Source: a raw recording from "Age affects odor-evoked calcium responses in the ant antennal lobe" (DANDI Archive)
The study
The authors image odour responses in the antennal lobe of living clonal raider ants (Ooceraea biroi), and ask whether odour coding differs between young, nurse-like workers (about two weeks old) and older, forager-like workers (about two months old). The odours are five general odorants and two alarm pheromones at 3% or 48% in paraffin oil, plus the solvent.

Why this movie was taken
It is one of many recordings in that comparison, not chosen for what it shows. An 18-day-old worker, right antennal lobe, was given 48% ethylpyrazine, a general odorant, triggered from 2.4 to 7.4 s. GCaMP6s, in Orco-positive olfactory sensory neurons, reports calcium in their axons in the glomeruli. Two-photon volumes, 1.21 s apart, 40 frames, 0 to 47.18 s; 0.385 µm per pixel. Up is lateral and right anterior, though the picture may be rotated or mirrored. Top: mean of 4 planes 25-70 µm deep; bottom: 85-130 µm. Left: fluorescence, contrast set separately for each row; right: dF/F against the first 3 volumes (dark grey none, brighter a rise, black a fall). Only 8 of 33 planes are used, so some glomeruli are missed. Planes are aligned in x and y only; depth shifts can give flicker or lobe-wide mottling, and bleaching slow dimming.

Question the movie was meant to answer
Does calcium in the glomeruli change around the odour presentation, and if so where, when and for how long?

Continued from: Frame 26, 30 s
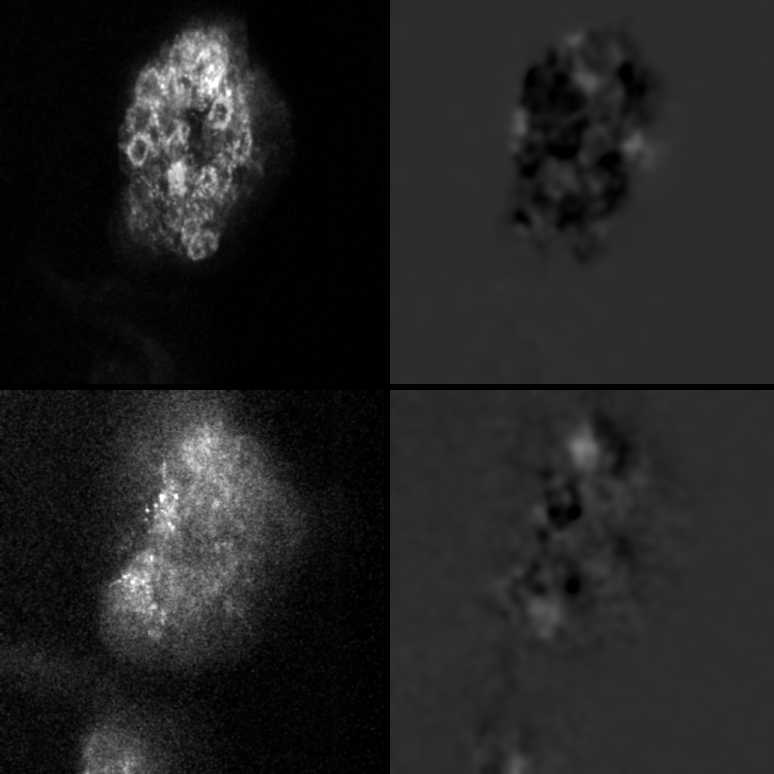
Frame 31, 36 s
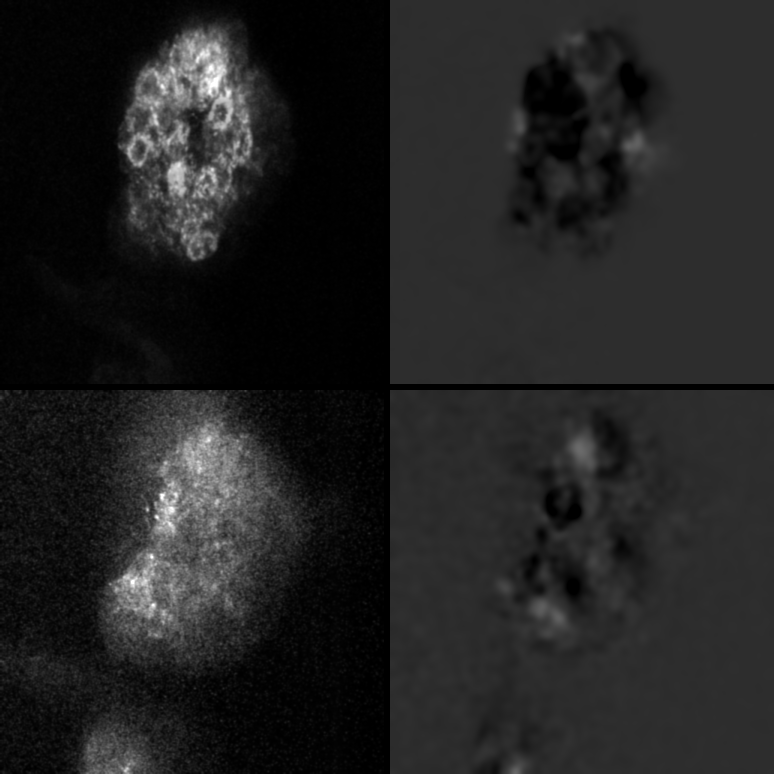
The sensory axons in the deep lateral glomerulus keep returning toward rest, with no new calcium response elsewhere. Their rise has faded from just under 40% at 30 s to just under 30%, about 29 s after the nominal odour end. The glomerulus is still visible in its place, only fainter, so slow calcium clearance or waning input explains its decline better than sliding out of the imaged planes.

The brain is calmer than in the preceding interval. Most shallow glomeruli keep their outlines while the falls across the lateral and posterior group deepen slightly and merge by 35-36 s. Slow depth drift or bleaching explains this better than inhibition beginning almost 30 s after the odour ended. The small rise at the shallow anterior margin fluctuates but does not build.

Over the nearby deep marginal cluster, the fall now forms a dark ring around a lighter core, probably a glomerular shell that has partly left the imaged planes. Nearer the medial end, the modest rise holds but breaks into patches. Some deep glomeruli are therefore being displaced while the lateral one recovers.

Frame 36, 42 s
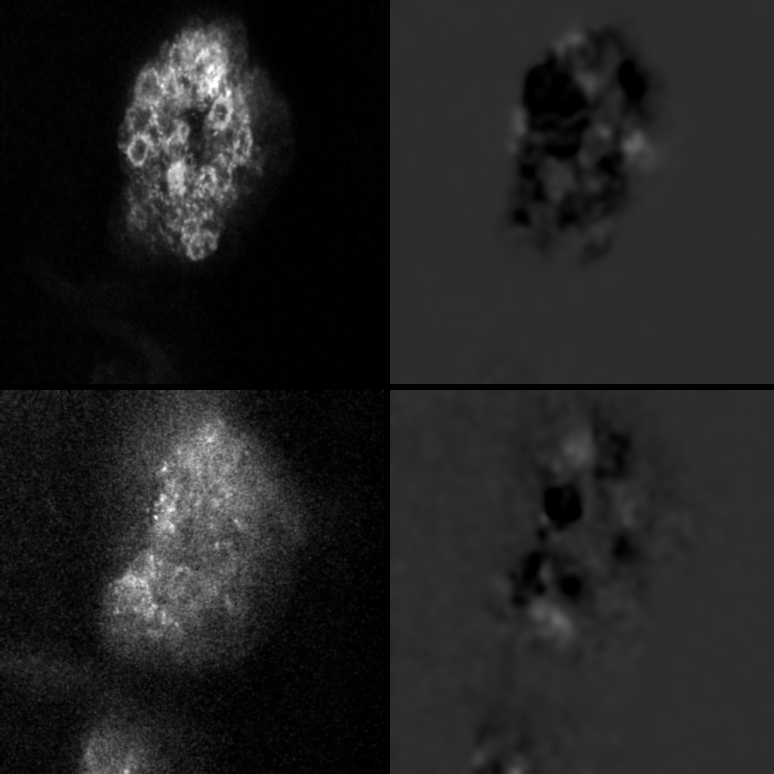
The sensory axons in the deep lateral glomerulus are close to rest again: their rise has roughly halved since 36 s, to about 15%, about 35 s after the nominal odour end. It fell volume by volume without a step and has become diffuse, as calcium clearing from the terminals would look. No new response appears elsewhere.

The ant's brain is drifting slowly rather than jolting. Shallow glomeruli keep their outlines, with the broad lateral and posterior falls and the small anterior rise little changed.

Deeper, at the marginal cluster beside the lateral glomerulus, the dark ring has filled in step by step until, by 42 s, the lighter core is nearly gone. The glomerulus has probably kept sliding out of the imaged planes, core after shell, and its remaining bright terminals now form a thinner string of puncta. Inhibition building about 35 s after the odour ended is less likely, though bleaching could add to the loss. Falls around the medial cluster have also deepened, but the medial rise is patchy rather than gone. Drift and bleaching may hasten the lateral decline, but its steady course does not need them.

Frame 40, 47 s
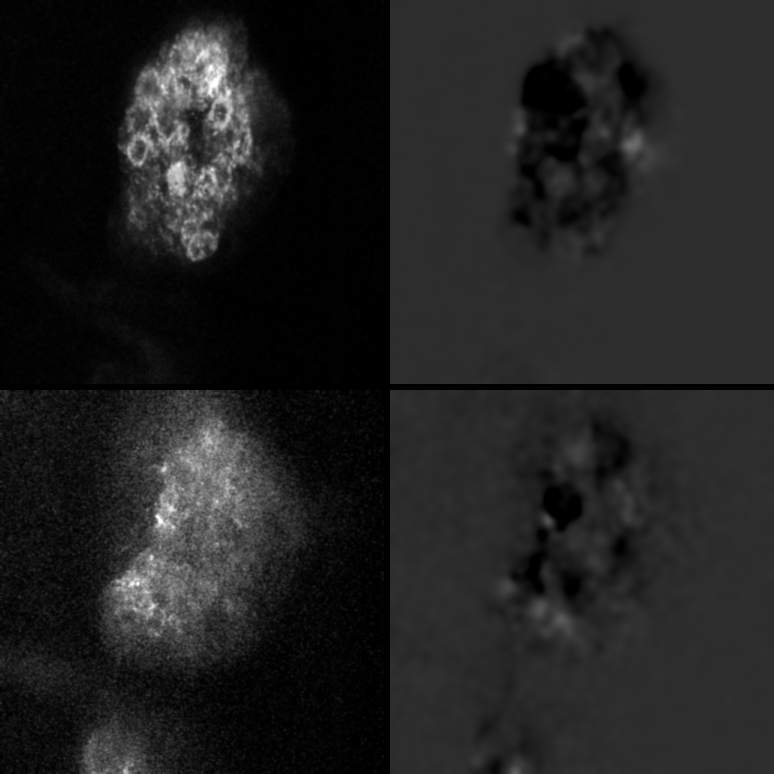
The sensory axons end the recording close to rest, about 40 s after the nominal odour end. The deep lateral glomerulus is now less than 10% above baseline. Its course, appearing from about 6 s, peaking near 90% at 11-12 s, falling to half by about 24 s and then fading smoothly, is most likely a long ethylpyrazine response in one set of axons. It outlasted both large jolts without a matching step, which displacement alone would not readily do. Weaker rises that peaked with it probably mark further, less sensitive glomeruli.

The recovery is not perfectly clean. Around the deep medial cluster, a small rise appeared on the posterior margin by 45 s and held, while the older rise nearby split into patches and the terminals resolved into brighter puncta. Continued slow depth drift explains this regrouping better than new firing so late. The fall over the marginal cluster persists, and the shallow lobe is now about a tenth dimmer overall, as gradual bleaching with some drift would leave it. Responses in unsampled planes could be missed, and solvent trials would show how much of the weaker pattern needs the odour.

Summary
In the ant's antennal lobe, odorant receptor/Orco channels drive sensory neurons to fire, and calcium entering their terminals triggers transmitter release within glomeruli. GCaMP6s reports only this presynaptic calcium. At rest (0-2 s), many shallow glomeruli had terminal-rich rims around dimmer cores, and dF/F was faintly mottled. After the trigger at 2.4 s, a shallow anterior glomerulus brightened at 5-6 s and a deep lateral one from about 6 s. The deep lateral rise passed 50% by 8 s, peaked near 90% at 11-12 s, fell to half by about 24 s and was almost gone by 47 s. It declined smoothly through brain jolts at 18 and 21 s. Weaker rises in the deep medial clusters, anterior to the lateral glomerulus and at the shallow margins peaked at about the same time. Depth jolts, slow drift and a gradual dimming of about a tenth, probably partly bleaching, produced most of the falls and much of the later mottling.

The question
Yes: calcium most likely rose in a few glomeruli after ethylpyrazine, late and for tens of seconds. The clearest is the deep lateral glomerulus, whose rise is glomerulus-sized, builds while surrounding tissue keeps its structure, and decays smoothly. A repeat with ethylpyrazine in this same ant gave a ring-shaped rise at the matching place with nearly the same time course, and a propionic acid trial gave none there. The repeat also showed weaker rises at the shallow anterior, shallow lateral and deep medial sites, so these are probable responders, though the shallow anterior signal came and went with its ring and cannot be timed securely. In another ant given ethylpyrazine, rises also lasted tens of seconds. The delay of about 3-4 s is probably largely vapour delivery. The long tail could be lingering odour, continued firing or slow calcium clearance; sensory axon calcium outlasting the odour is known in Drosophila (PMC5960692). Falls are not convincing inhibition. Recruitment looks selective rather than lobe-wide in these planes, but responses in unseen planes remain possible, and a solvent trial is still needed.

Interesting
1. One central shallow glomerulus stays bright and nearly solid throughout, while many neighbours have dim cores. Its axons may fill the core or be unusually dense; a section through the cap of a shell could look similar. The appearance is clear, but I have low confidence in its meaning. A high-resolution stack with a synaptic marker would test it.

2. A structure medial to the lobe brightened with the deep lateral glomerulus, peaking at 11-13 s and fading with it, without following the jolts. It could be part of the opposite antennal lobe, stimulated through the other antenna, or another brain region holding labelled axons. The timing is clear, but the identity is a guess and the rise was weak in the repeat. Imaging a wider field would test it.

3. The brain moved in jolts, leaving at 18 s and returning at 19 s, then again at 21 and 22 s. Muscle contraction, perhaps from feeding or antennal movement, could cause this. I am fairly sure of movement but not of its source or any link to odour. Filming the antennae and mouthparts alongside a calcium-insensitive marker, with solvent trials, would test it.

